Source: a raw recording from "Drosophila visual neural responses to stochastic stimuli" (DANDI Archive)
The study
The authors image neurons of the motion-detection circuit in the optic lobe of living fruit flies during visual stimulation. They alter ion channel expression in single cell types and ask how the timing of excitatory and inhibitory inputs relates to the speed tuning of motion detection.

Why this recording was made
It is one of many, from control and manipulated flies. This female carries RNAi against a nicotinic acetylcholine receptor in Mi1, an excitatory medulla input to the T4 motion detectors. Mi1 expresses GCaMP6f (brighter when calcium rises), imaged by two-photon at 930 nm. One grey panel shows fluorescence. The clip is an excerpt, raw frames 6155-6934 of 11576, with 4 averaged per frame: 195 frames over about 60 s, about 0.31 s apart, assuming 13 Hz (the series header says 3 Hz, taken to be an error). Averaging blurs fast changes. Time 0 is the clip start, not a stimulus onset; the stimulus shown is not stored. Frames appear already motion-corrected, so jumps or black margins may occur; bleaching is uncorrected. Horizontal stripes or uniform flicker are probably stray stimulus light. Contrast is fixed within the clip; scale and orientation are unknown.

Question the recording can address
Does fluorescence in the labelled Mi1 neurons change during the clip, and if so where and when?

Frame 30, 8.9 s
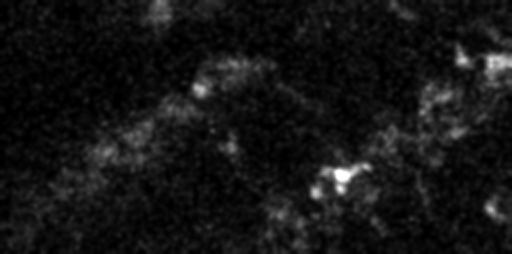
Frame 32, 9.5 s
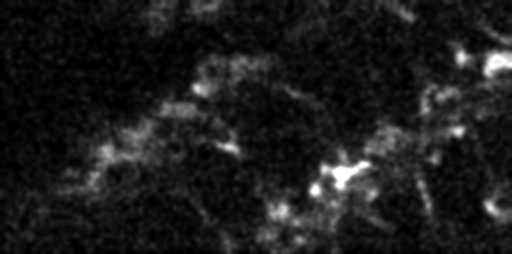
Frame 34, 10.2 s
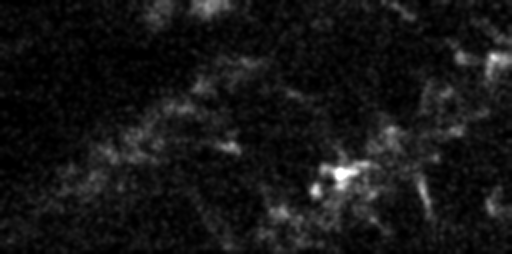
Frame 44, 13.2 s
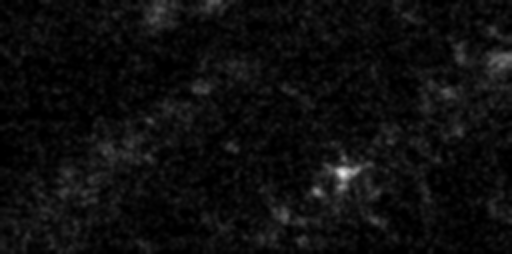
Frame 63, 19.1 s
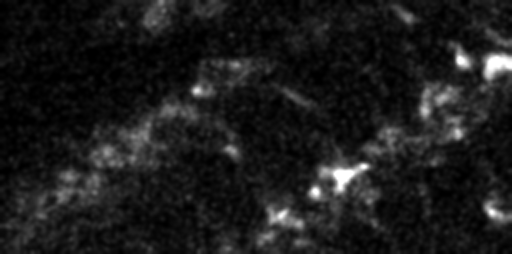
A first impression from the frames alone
One probable Mi1 cell body runs nearly opposite to the strong arbor surges. Frames: this patch is bright at 6.8, 16.9, 25.5, 35.7-37.8, 45.8-47.7 and 54.5-58.2 s. It is no brighter, or dimmer, when the arbors surge near 9.5, 28.9, 49.2 and 59.1 s. At 54.5 s it is already bright while almost all arbors are near their trough, so in that cycle it leads the network. Inference: the cell may view a part of the scene that brightens earlier in the cycle, or may not share the dominant drive. A lagging copy of the local arbors does not explain it. A stimulus-locked depth shift could.

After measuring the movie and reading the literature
Cell body follows one end of the branches
In one fly recording, one probable nerve cell body seems out of step with most labelled branches, but its brightness closely follows a one-second-smoothed version of activity at one end of the branch band, so it is not running opposite to the network; why that end differs was not tested.

What could not be tested comes first. The stimulus is not stored, there is no red channel and no volume, so scene position, depth movement and the identity of the cell remain open. The case is one patch in one fly over six surges.

Most labelled arbors brighten together about every 9.85 s. The first reader saw a probable cell body outside the band that seemed to run opposite. The patch is real (swing 256 against 20 in same-row background), but it falls at four of six surges and rises at two. Its zero-lag correlation with the arbors is +0.16. Its peaks fall from 4.6 s before to 1.2 s after surge onset, complete cycles correlate at only 0.09 on average, and the 'bright before, dim during' pattern ranks 12th of 32 phases. That meets the reader's own refutation criterion, although six cycles cannot rule out a loose preference.

The reader rejected a lagging copy of local arbors. Compared with the far-left end of the band, that copy fits. Smoothed over 1 s it predicts the patch at r 0.80; after correction for choosing segment and time constant, 0 of 180 shifts reach this. It holds in three of three thirds of the clip and predicts held-out data at r 0.82. The left end surges least (39 units, against 132-169 in segments 2-3), and its surge steps agree in sign with the patch in five of six cases.

Some measurements weaken this. A dark area on the left, swinging only 13 units, also gives r 0.66, so weak shared light or scatter contributes; removing background lowers the match to 0.68, and cutting 20 px of border to 0.67. Outside surges a central segment matches too (0.66), so the difference lies mainly in the surges.

Averaging four raw frames sets 0.31 s resolution, so the one-frame lag is not a measured delay. The 60 s excerpt gives few cycles. One optical plane can miss the cell's own arbor. None of these would create a 256-unit local signal, but the excerpt could make a chance run of cycles look like opposition.

In three other movies a local arbor match beyond the selection-corrected null was found in four of six cell bodies, marginally in a fifth and not in the sixth. The anti-surge timing was not seen to repeat, and no other RNAi movie showed a cell body.

Retinotopy plus a slow cell-body signal is the likeliest but untested cause; columnar retinotopy is established (PMC5435463). The source paper could not be opened. The finding is ordinary.

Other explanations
1. Shared slow light or scattered/out-of-focus glow on the left side making the match look more local than it is (about 10%). For: dark-left r 0.66. Against: swing 13 against 256; same-row background subtraction leaves r 0.80; partial r 0.68.
2. Local loss of the surge drive in left-end arbors and this cell, from RNAi or heterogeneity, not from scene position (about 8%). For: same data; stimulus unknown. Against: nothing decisive. Control cell bodies also depart from pooled arbors (zero-lag r 0.66-0.72 controls a/b of other4, 0.35 and 0.72 other6).
3. Stimulus-locked depth shift (about 4%). For: cannot be tested without a red marker. Against: somaL and somaR r -0.06, in-plane shifts unrelated, no reproducible cycle.
4. True early responder (about 3%). For: bright before 4 of 6 surges. Against: seg0 also rises at 54.2-54.5 s; best lag puts the patch one frame behind; no stable phase.
5. Non-Mi1 labelled cell or other cause (about 5%). Identity untested.

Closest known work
Nearest opened: PMC5435463 (passages): optic-lobe neuropiles are retinotopic column arrays, with Mi1 feeding T4. Same: predicts different timing at different band positions. Differs: anatomy, no calcium. Nothing of general interest is left as new; only this one-clip example of a cell body matching one end of the band.
PMC6823504 (opened passages): Mi1 arbors under stochastic full-field stimuli at about 13 Hz. Differs: voltage and glutamate sensors; no cell-body timing in the passages read.
PMC6079023 (opened passages): Mi1 calcium in layers 8-10 on L1 activation. Differs: ex vivo; arbor ROI.
PMC6664352 (not opened, abstract): review on calcium signals in cell bodies, axons and dendrites.
PMC7485980 (opened passages): serotonin and visual neurons; not relevant to timing.

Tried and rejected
Antiphase (zero-lag r +0.16). Stable phase lead (rank 12/32, cycle r 0.09). Low-passed pooled arbors as source (r 0.09). Central segments over the whole clip (inside shift null). In-plane drift and saturation (at most 0.4% of pixels per frame). Stray light as sole cause; a minor contribution was not rejected. Border artefact as sole cause (r 0.67 with 20 px removed).

